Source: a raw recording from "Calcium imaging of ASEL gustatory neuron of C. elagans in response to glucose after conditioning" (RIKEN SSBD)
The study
Adult worms expressing the FRET calcium indicator YC2.60 in the taste neuron ASEL are kept overnight on NaCl-free plates with 100 mM glucose (conditioned) or without (naive), then imaged in a microfluidic device while glucose at the nose is stepped. Groups are naive wild type, conditioned wild type and conditioned unc-13(e51), a mutant defective in synaptic transmission.

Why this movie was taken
It is one of several naive wild-type recordings, the control group. It shows one worm's head in three panels of the same field: CFP (left), YFP (middle), and YFP/CFP ratio (right), from blue (1.4 or less, lower calcium) to red (3.4 or more, higher calcium), with brightness following total fluorescence. There are 241 frames over about 132 s (mean 0.548 s per frame), at 0.4 µm per pixel. Glucose goes from 15 to 0 mM at about frame 101 (about 55 s) and back to 15 mM at about frame 201 (about 110 s); these switch frames are inferred from the protocol. Images are background-subtracted and smoothed, without motion, bleaching or bleed-through correction. Movement and focus alter brightness; colour at dim edges or in autofluorescent tissue is not a calcium readout.

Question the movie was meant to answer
Does the ASEL calcium signal in a naive wild-type worm change when glucose is removed or returned, and if so, how and when?

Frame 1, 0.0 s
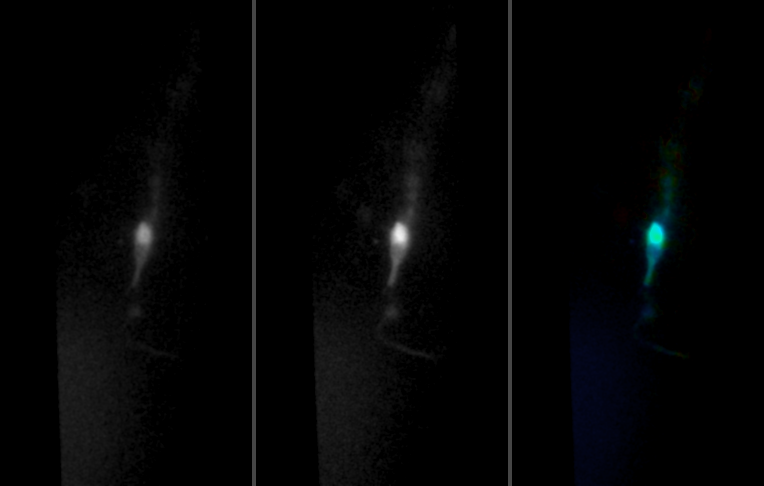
ASEL, the left ASE taste neuron, is resting in 15 mM glucose with a low-to-middle calcium level, and this serves as the baseline for the glucose steps. A dendrite carries signals from its ciliated tip at the nose to the soma, and an axon in the nerve ring drives downstream interneurons. From other work, ASEL is an ON cell for NaCl: cGMP signalling opens TAX-2/TAX-4 channels, the cell depolarizes, and voltage-gated calcium channels admit calcium. How it detects glucose is less settled. When calcium binds YC2.60, FRET raises YFP and lowers CFP, so a true response should move the two in opposite directions.

Glucose will be removed at about 55 s and returned at about 110 s, to test whether this naive cell, not kept on glucose overnight, reports either change.

The soma ratio lies below mid-scale, roughly 2, slightly higher in the centre than at the edge. One frame cannot show whether that level is stable. A tapered process leaves the soma, and beyond it a thin curved neurite runs sideways, probably the axon; the diffuse band at the opposite end could be an out-of-focus dendrite or autofluorescent tissue. These are too dim for a reliable calcium reading, so the soma is the place to watch.

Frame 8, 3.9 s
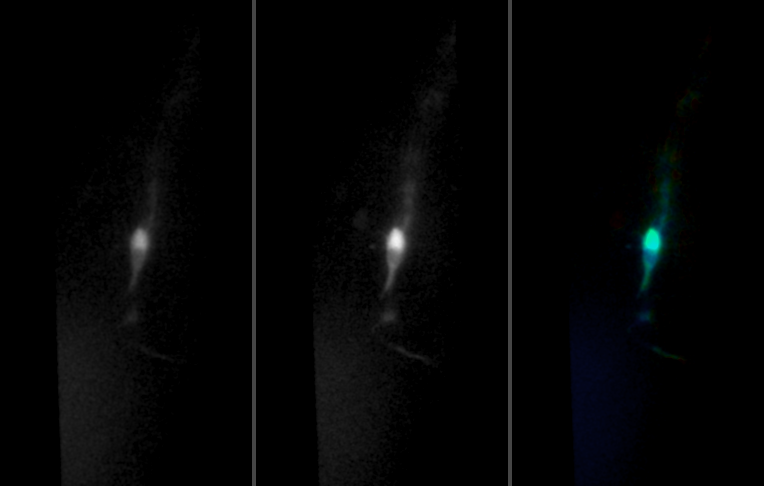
ASEL stays near its resting calcium level in unchanged 15 mM glucose, though the soma ratio wavers and ends slightly higher. It dips back close to its starting value at about 2.2 s, then edges up through 3.3 and 3.9 s, still below mid-scale. Because glucose has not been stepped, this small drift cannot be a response to its removal or return.

The worm also shifts slightly from about 2.2 s: the soma slides toward the thin neurite, and the neurite's curve changes visibility as parts leave focus. The ratio rise accompanies this motion, and CFP shows no obvious fall to match it, so FRET gain is not established. A small spontaneous calcium rise is possible, perhaps from fluctuating membrane voltage or synaptic and modulatory input, but a motion or focus effect explains it equally well. The baseline therefore has some wander, and a glucose response will need to be larger or clearly time-locked to the switch.

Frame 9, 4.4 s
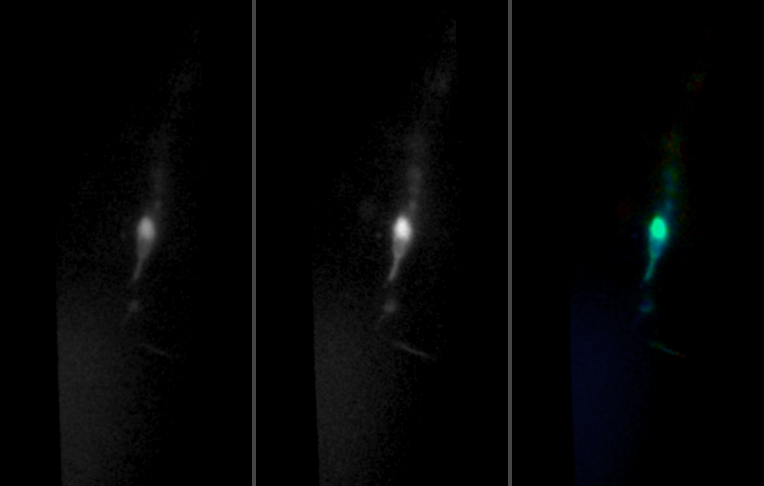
ASEL's calcium reading edges up again in unchanged 15 mM glucose, with the soma ratio rising from about 2.04 to 2.09, still below mid-scale and fairly even across the cell body. Both channels dim in the soma during this step, CFP by about 7% and YFP by about 5%. The rise therefore comes from unequal dimming rather than the opposite change that FRET gain would give, and it cannot be separated from a focus shift. If it is calcium, a slight spontaneous depolarization opening voltage-gated channels is a plausible source; the glucose switch is still about 50 s away.

The worm moves at the same time, so motion or focus remains a strong alternative. The soma and its tapered process slide back away from the thin neurite, reversing the earlier drift, while the neurite shifts much less. The head tissue is therefore stretching or bending rather than moving as one piece, probably through head-muscle activity. The higher ratio did not reverse along with the position, but later frames must show whether it lasts.

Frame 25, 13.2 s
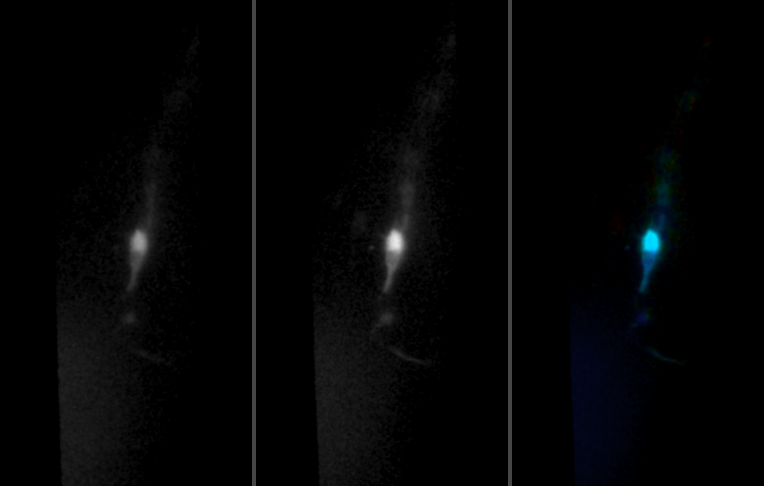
ASEL's calcium probably falls in unchanged 15 mM glucose, undoing the earlier small rise and then carrying the cell slightly below its starting level. The soma ratio holds near 2.08 until about 7.7 s, then declines steadily through the soma and tapered process to about 1.90 at 13.2 s, roughly 6% under the first frame. Between 6.6 and 11.0 s, with the soma in the same place, CFP brightens by about 4% as YFP dims by about 3%, as weaker FRET would produce. YFP bleaching could contribute, since it also unmasks CFP, but motion explains the fall poorly. A plausible cause is that voltage-gated calcium entry eases while pumps and exchangers clear calcium over seconds.

From about 6 s, the thin neurite can be traced through a hooked bend back to the swelling beyond the tapered process. This continuity strengthens its identification as ASEL's axon; the bend fades again when the head shifts by 13.2 s.

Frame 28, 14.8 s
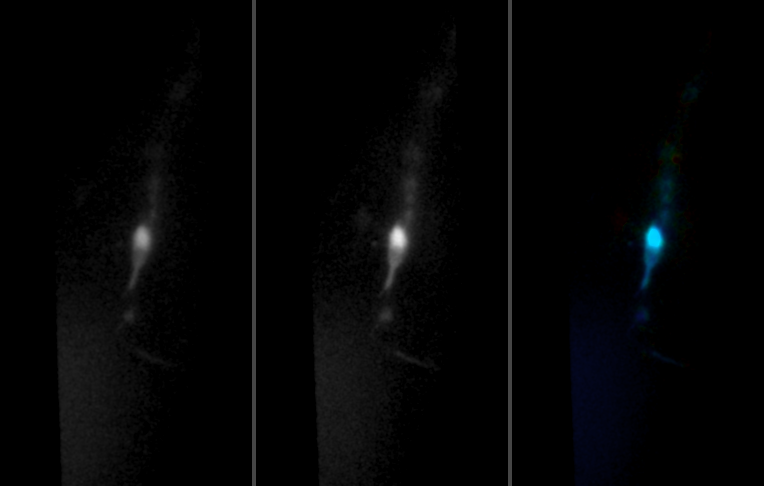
ASEL stays close to its recent calcium level in unchanged 15 mM glucose, with at most a slight continuation of the earlier decline. The soma ratio slips a little by 14.3 s and then holds. The soma has barely moved by then, so head movement is not an obvious cause, but the step is near the frame-to-frame variation, and YFP bleaching could produce the same slow drift. If it is calcium, pumps and exchangers are probably finishing the clearance after the small rise, with little new entry through voltage-gated channels.

The head moves mainly in the last half second. The soma, tapered process and swelling shift away from the axon segment, which follows only about half as far. Head muscles are therefore probably still flexing the tissue around the neuron, yet the soma ratio hardly changes during this shift, so movements this small need not disturb the soma reading much.

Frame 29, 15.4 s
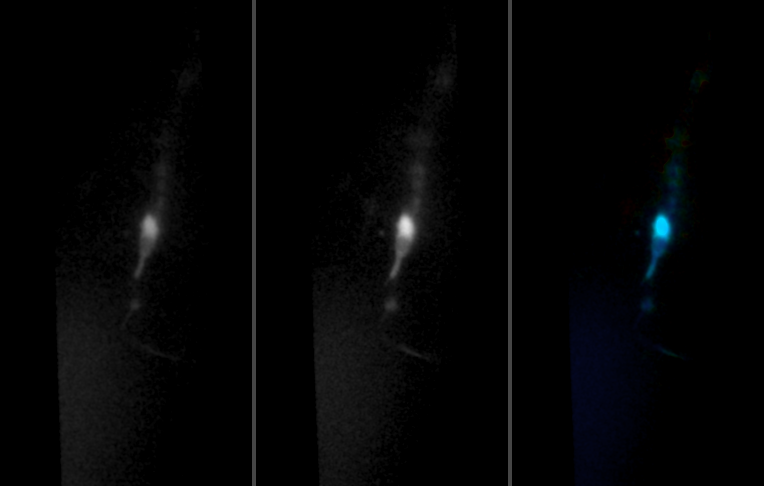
ASEL holds its calcium level in unchanged 15 mM glucose: the soma ratio stays near 1.87 even as the head makes a larger movement. CFP and YFP dim together by about 6% in the soma, the signature of a focus change that the ratio cancels, rather than the opposite change that calcium would give. The slow decline does not continue over this half second, and calcium entry and removal are probably near balance. The base of the tapered process reads about a tenth lower than the soma, but it has done so since the first frame, so this is a standing difference and not local calcium clearance during the movement.

The soma, tapered process and swelling shift further in the direction they had begun to move, and the axon segment follows part of the way. The diffuse band beyond the soma moves most and the axon least, so the head is probably still bending or lengthening under muscle activity as well as sliding. The steady soma ratio strengthens the case that modest motion alone need not produce a false calcium signal.

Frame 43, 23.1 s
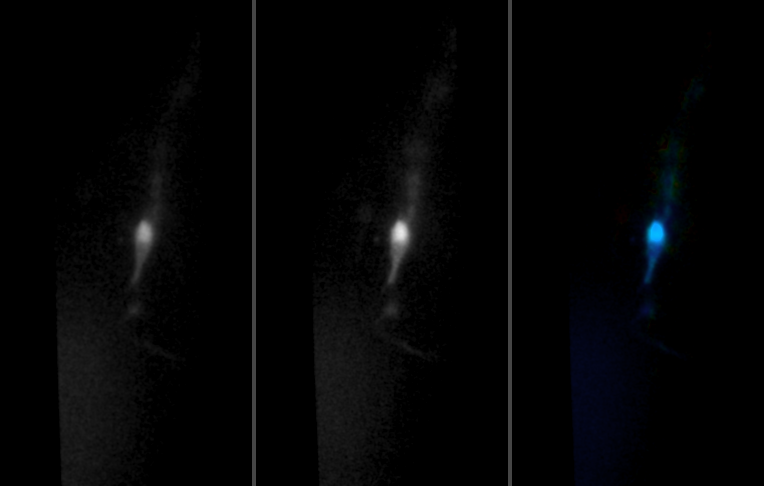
ASEL's calcium probably declines further in unchanged 15 mM glucose, so the balance suggested at 15.4 s was only a pause. The soma ratio is flat near 1.85 to about 18.7 s, then falls to about 1.78 by 21 s and stays there, with the tapered process falling alongside. The cell is now about 12% below its starting ratio, so this is more than recovery from the earlier small rise. Slight hyperpolarization or less tonic entry through voltage-gated channels, with pumps and exchangers still extruding calcium, would lower both compartments together. CFP in the soma gains about 9% while YFP gains only about 3%: returning focus brightens both, and weaker FRET would tilt the gain toward CFP. Uncorrected YFP bleaching could produce a similar slow tilt.

The soma also slides gradually back toward the axon, the swelling follows and the axon segment hardly moves, so the tissue between them shortens slightly. Because the ratio held through the larger shift at 15.4 s, motion alone explains the fall poorly. A sloping baseline means that only a break in this trend at the switch would count as a glucose response.

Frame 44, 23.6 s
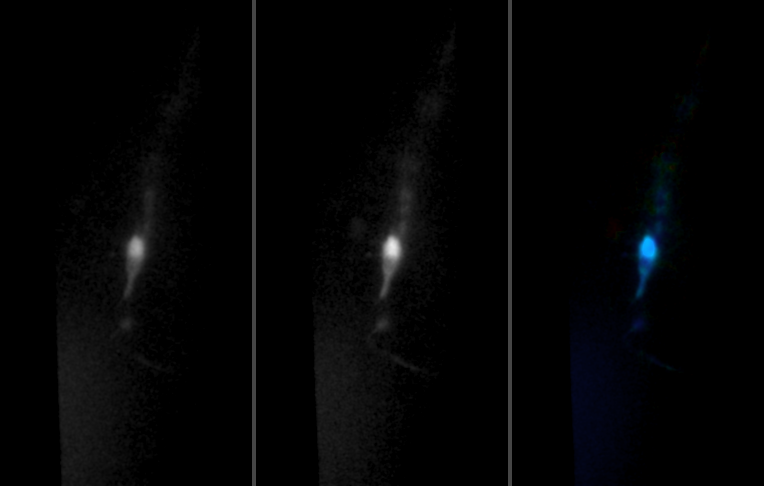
ASEL shows no clear calcium change in unchanged 15 mM glucose: the soma ratio stays at the low level reached by 23.1 s, with any further dip near the frame-to-frame variation. CFP brightens slightly and YFP hardly changes as the head moves, so the two do not separate in opposite directions. The slow decline thus neither visibly steepens nor reverses here. The tapered process reads close to the soma along its length, so this jump does not create a local low patch.

The head makes a quick jump along the neuron's long axis. The soma, swelling, axon segment and diffuse band all move by about the same amount, so the tissue slides nearly as one piece, unlike the earlier stretching; body-wall muscle or slippage in the channel could produce this. The axon's hooked bend is easier to follow in YFP, again supporting its continuity with the swelling.

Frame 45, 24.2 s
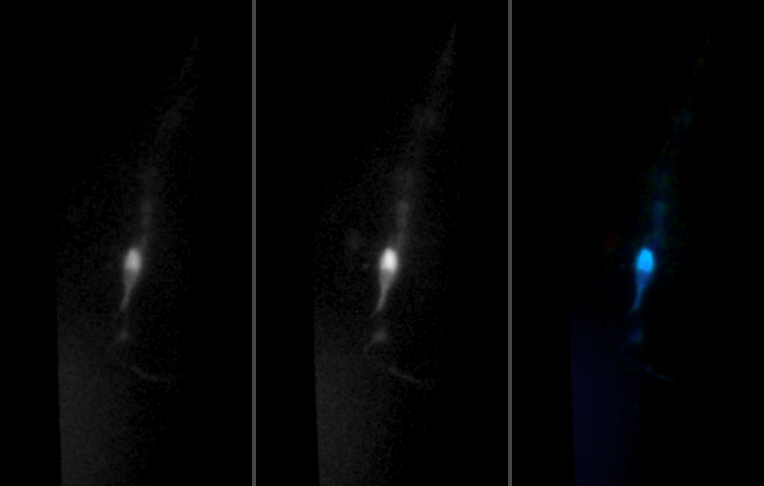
ASEL's soma stays near its low resting calcium level in unchanged 15 mM glucose. Its ratio holds near 1.74, and CFP and YFP show no opposite change, so the slow decline has neither sped up nor reversed.

The tapered process holds too. It reads 4 to 9% below the soma, about what it read at 23.1 s before the movement, so there is no sign that calcium is falling faster in this thin compartment than in the cell body. The small standing difference between process and soma may be optical or a truly lower local calcium level; one shift of the head cannot separate them.

The head slides along the neuron's long axis, toward the axon side. Soma, swelling and axon segment travel nearly together, so the tissue again shifts almost as one piece, probably driven by body-wall muscle. The axon's hooked bend partly fades, probably by leaving focus.

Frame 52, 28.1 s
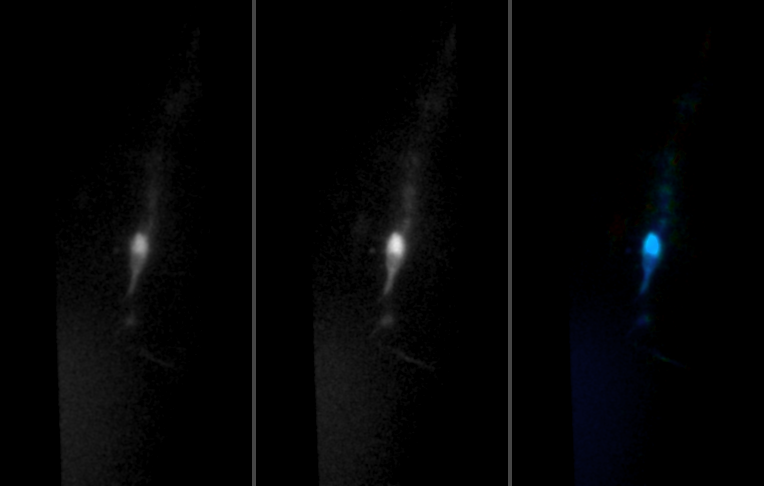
ASEL's soma probably holds a low, steady calcium level in unchanged 15 mM glucose. Its ratio stays between about 1.71 and 1.76, and CFP and YFP show no sustained opposite change. The slow decline has therefore levelled off for now, as if residual calcium entry and extrusion are again close to balance.

The tapered process is steady as well. Its base stays slightly below the soma, even around 26.4 to 26.9 s when the head hardly moves, as it has in most frames since the start. This is a standing difference, from steady channel misalignment, out-of-focus light or truly lower local calcium, rather than a product of movement.

The head slides back away from the axon side, fastest near 25 s and then slowly. Soma, swelling and axon segment travel together, so body-wall muscle or slippage in the channel probably moves the tissue as one piece, without disturbing the soma's reading.

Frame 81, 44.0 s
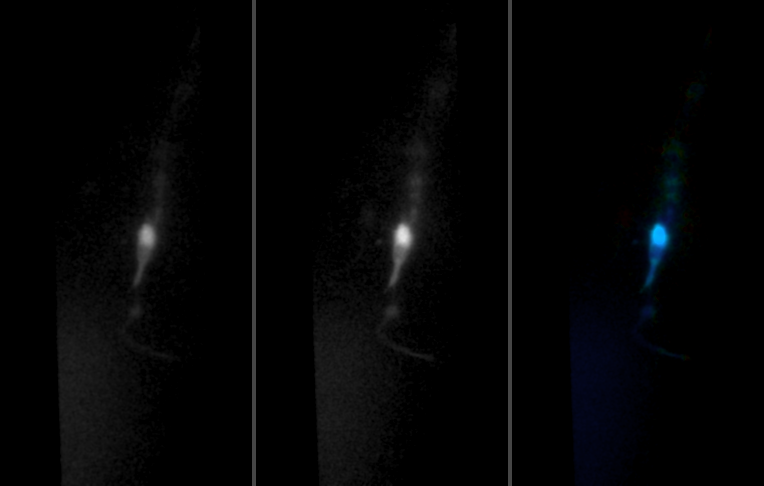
ASEL's resting calcium dips slightly and then recovers in unchanged 15 mM glucose. The soma ratio slips from about 31 s to its lowest point, about 1.67, near 38.5 s, then climbs to about 1.79 by 42.4 s and settles at 1.76 by 44.0 s, its 28.1 s level, so the steady balance noted then did not hold. During the climb CFP falls by about 5% and YFP rises by about 2% while the soma barely moves, so the recovery is probably a small true calcium rise. Voltage-gated entry may ease and then resume against continuing extrusion. YFP bleaching could add to the fall but cannot produce the recovery, which makes bleaching alone a poor account of the wander. This precedes the inferred switch by about 11 s, so a response must stand out from such slow rebounds.

The far part of the tapered process rises with the soma, while its base stays slightly lower, keeping the standing difference there, of calcium or optical origin. The head slides slowly away from the axon side, and the hooked bend comes into focus, tracing the axon continuously from the swelling.

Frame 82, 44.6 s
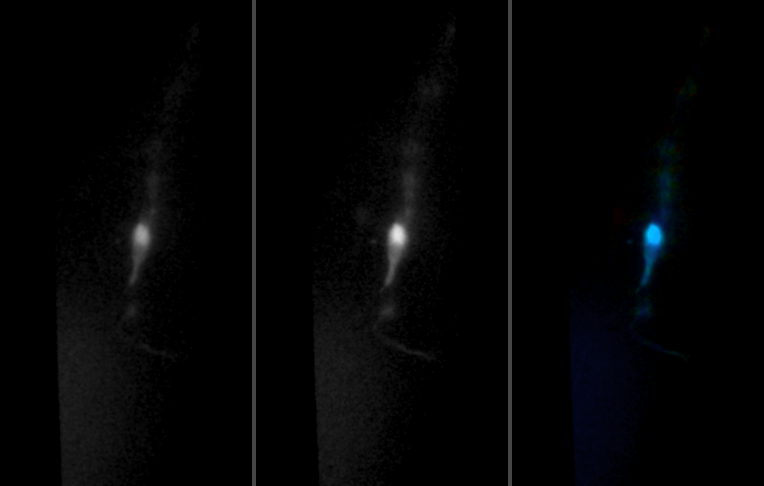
ASEL holds its resting calcium level in unchanged 15 mM glucose. The soma ratio stays at the value it recovered by 44.0 s, and CFP and YFP show no clear opposite change, so the slow rebound neither continues nor reverses over this half second. Calcium entry and extrusion are probably near balance, about 10 s before the inferred switch.

The head swings sideways, unlike the earlier slides along the neuron's long axis. The soma and diffuse band shift most, the swelling somewhat less, and the axon segment hardly at all, so the tissue pivots near the axon, probably through unequal contraction of head muscles on opposite sides. The soma reading therefore also tolerates a small sideways swing.

The axon becomes fainter and its hooked bend harder to trace, probably as it leaves focus. The base of the tapered process keeps the same small deficit relative to the soma before and during the swing, so the swing does not help decide whether that difference is optical or calcium.

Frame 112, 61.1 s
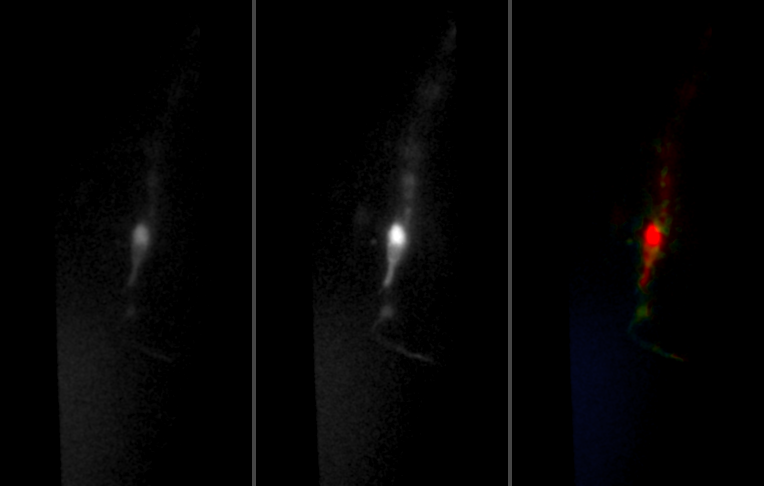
ASEL now gives a strong calcium response, time-locked to glucose removal. The soma ratio stays near 1.8 through 55.0 s, is up on the next frame, at about 55.5 s, and nearly doubles to about 3.5, the top of the scale, by 59.4 s, where it holds to about 61.6 s. CFP dims by about a third while YFP brightens by about a quarter with little head movement, so this is real FRET gain. Removal probably depolarizes the cell and opens voltage-gated calcium channels, an OFF-type response, opposite in sign to its known NaCl ON response; osmotic or flow changes at the switch are not excluded.

The far tapered process leads: it has made almost half of its rise by 55.5 s, when the soma has made about a sixth. The swelling and axon also run ahead. High surface-to-volume ratio probably lets entering calcium build up faster there; the L-type channel EGL-19 is found in ASEL's dendrite, soma and axon (PMC6401061), so entry could be local. The far process and swelling ease by 61 s while the soma is still on its plateau. The diffuse band also rises ahead of the soma and to a higher ratio, which scattered soma light could not do, so it probably includes out-of-focus ASEL dendrite.

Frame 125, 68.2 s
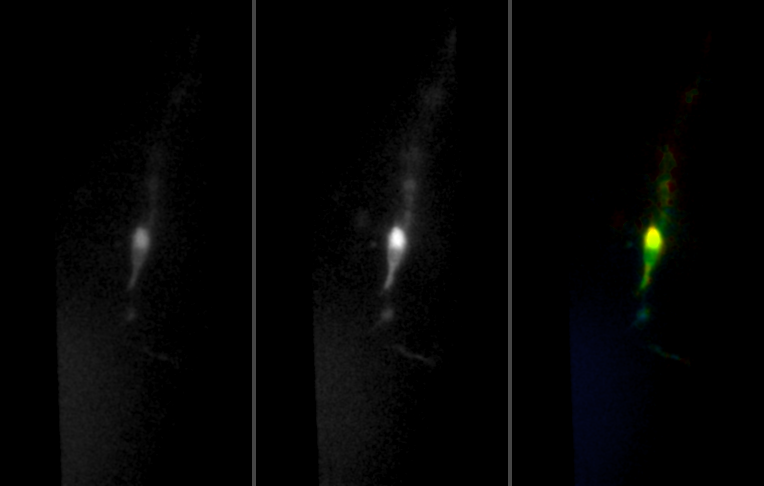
ASEL's calcium response is already fading although glucose is still absent, so the cell probably reports the step down more than the continued absence. The soma ratio leaves the top of the scale from about 62 s and falls steadily to about 2.84 at 68.2 s, still well above mid-scale and keeping roughly 60% of its rise. CFP brightens by about a fifth as YFP dims slightly, with little head movement, so this is real loss of FRET. Sensory adaptation, or repolarization with inactivation of calcium channels, probably cuts entry while pumps and exchangers clear calcium. High-affinity YC2.60 may release calcium slowly, so true clearance could be faster.

The far tapered process falls ahead of the soma, as it led the rise, and keeps a little under half of its rise by 68 s, which fits its greater membrane area per volume. Its base reads lowest, but that is the same standing offset it had at rest. The swelling and axon are nearest to resting, with about a third of their rise left; the diffuse band falls too, further supporting a dendritic contribution.

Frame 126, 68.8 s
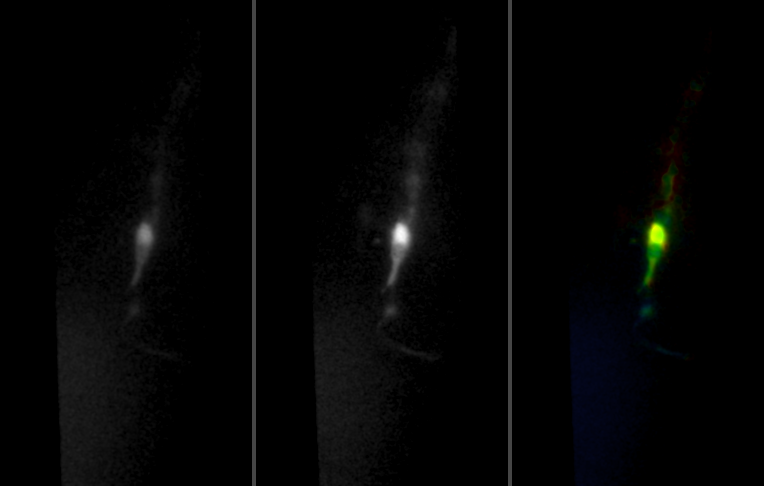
ASEL's calcium is still falling while glucose stays absent, so the response to removal is ending rather than being held at its peak. The soma ratio slips a little further, from about 2.84 to 2.78, continuing the decline under way since about 62 s. CFP and YFP both dim slightly over this half second as the head moves, so the evidence is the trend more than this one step. Extrusion probably still outpaces calcium entry, with slow release from YC2.60 perhaps stretching the tail.

The head slides away from the axon side; soma and swelling travel nearly together and the axon segment about half as far. The axon's hooked bend returns to focus in YFP, again joining it to the swelling. Axon and swelling remain above rest, each keeping about a third of its rise, so they are further recovered than the soma but not yet back. The base of the tapered process stays lower than the soma by its usual margin.

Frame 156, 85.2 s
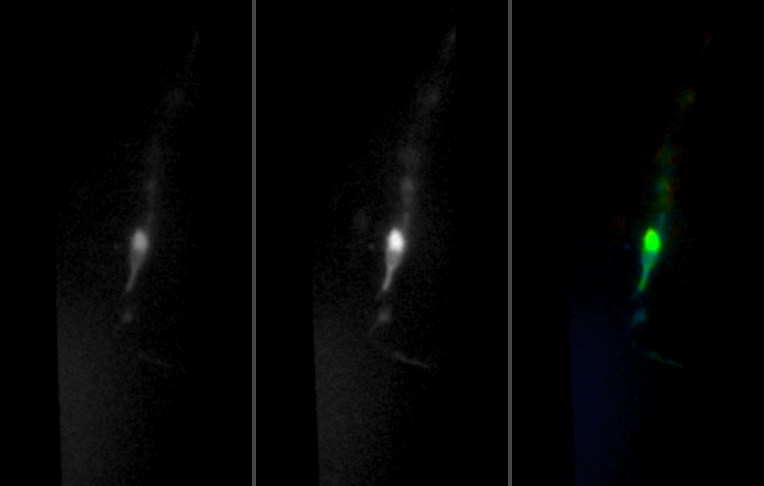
ASEL's calcium recovery is uneven with glucose still absent. The soma ratio first stalls on a shoulder near 2.8 until about 73.7 s, touching 2.89 at 72.6 s, then drops quickly to about 2.64 by 74.8 s. It is nearly flat at about 2.6 to 80.3 s, then slopes down to about mid-scale at 85.2 s, with over a third of its rise still left. CFP in the soma gains about 11% across the interval while YFP loses about 3%, which fits loss of FRET. Residual calcium entry probably balances extrusion on the shoulder and then eases; slow release from YC2.60 may stretch the tail.

The far tapered process and swelling lift slightly at 71.5 to 73.2 s, on the soma's shoulder, while the head is nearly still. A brief bout of renewed depolarization is therefore plausible, though the swelling is dim and this is close to its noise. All compartments then fall together, the base of the process keeping its usual offset. From about 78 s the head slides toward the axon side nearly as one piece, after the quick drop.

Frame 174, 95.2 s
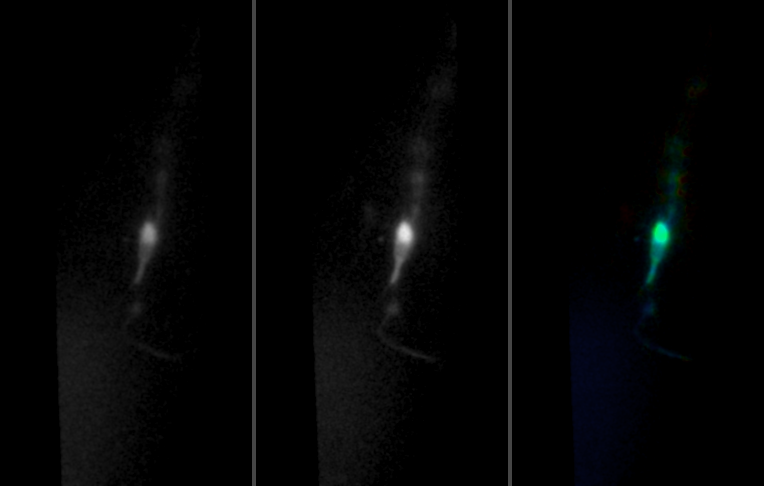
ASEL loses more of its remaining calcium in a late step, with glucose still absent. The soma ratio eases to about 2.35 by 86.9 s and stays nearly level to 91.9 s, then falls to about 2.14 by 94.1 s and holds there at 95.2 s. That leaves about a fifth of the rise above the level just before removal. The recovery therefore alternates slow stretches with faster drops, as it did near 74 s, as if residual calcium entry holds for several seconds and then eases, letting pumps and exchangers pull calcium down. A late repolarization that closes voltage-gated channels would do this. Glucose return is not expected until about 110 s, so it should not be the cause.

In the soma CFP brightens by about 5% as YFP dims by about 3% from 91.9 to 95.2 s, which fits FRET loss; gradual bleaching would not produce so abrupt a step. The tapered process falls with the soma, without a resolvable lead. The head slides away from the axon side mostly before 91.8 s and is nearly still during the fall, making motion an unlikely cause. The axon's hooked bend is in focus and reads low, close to rest.

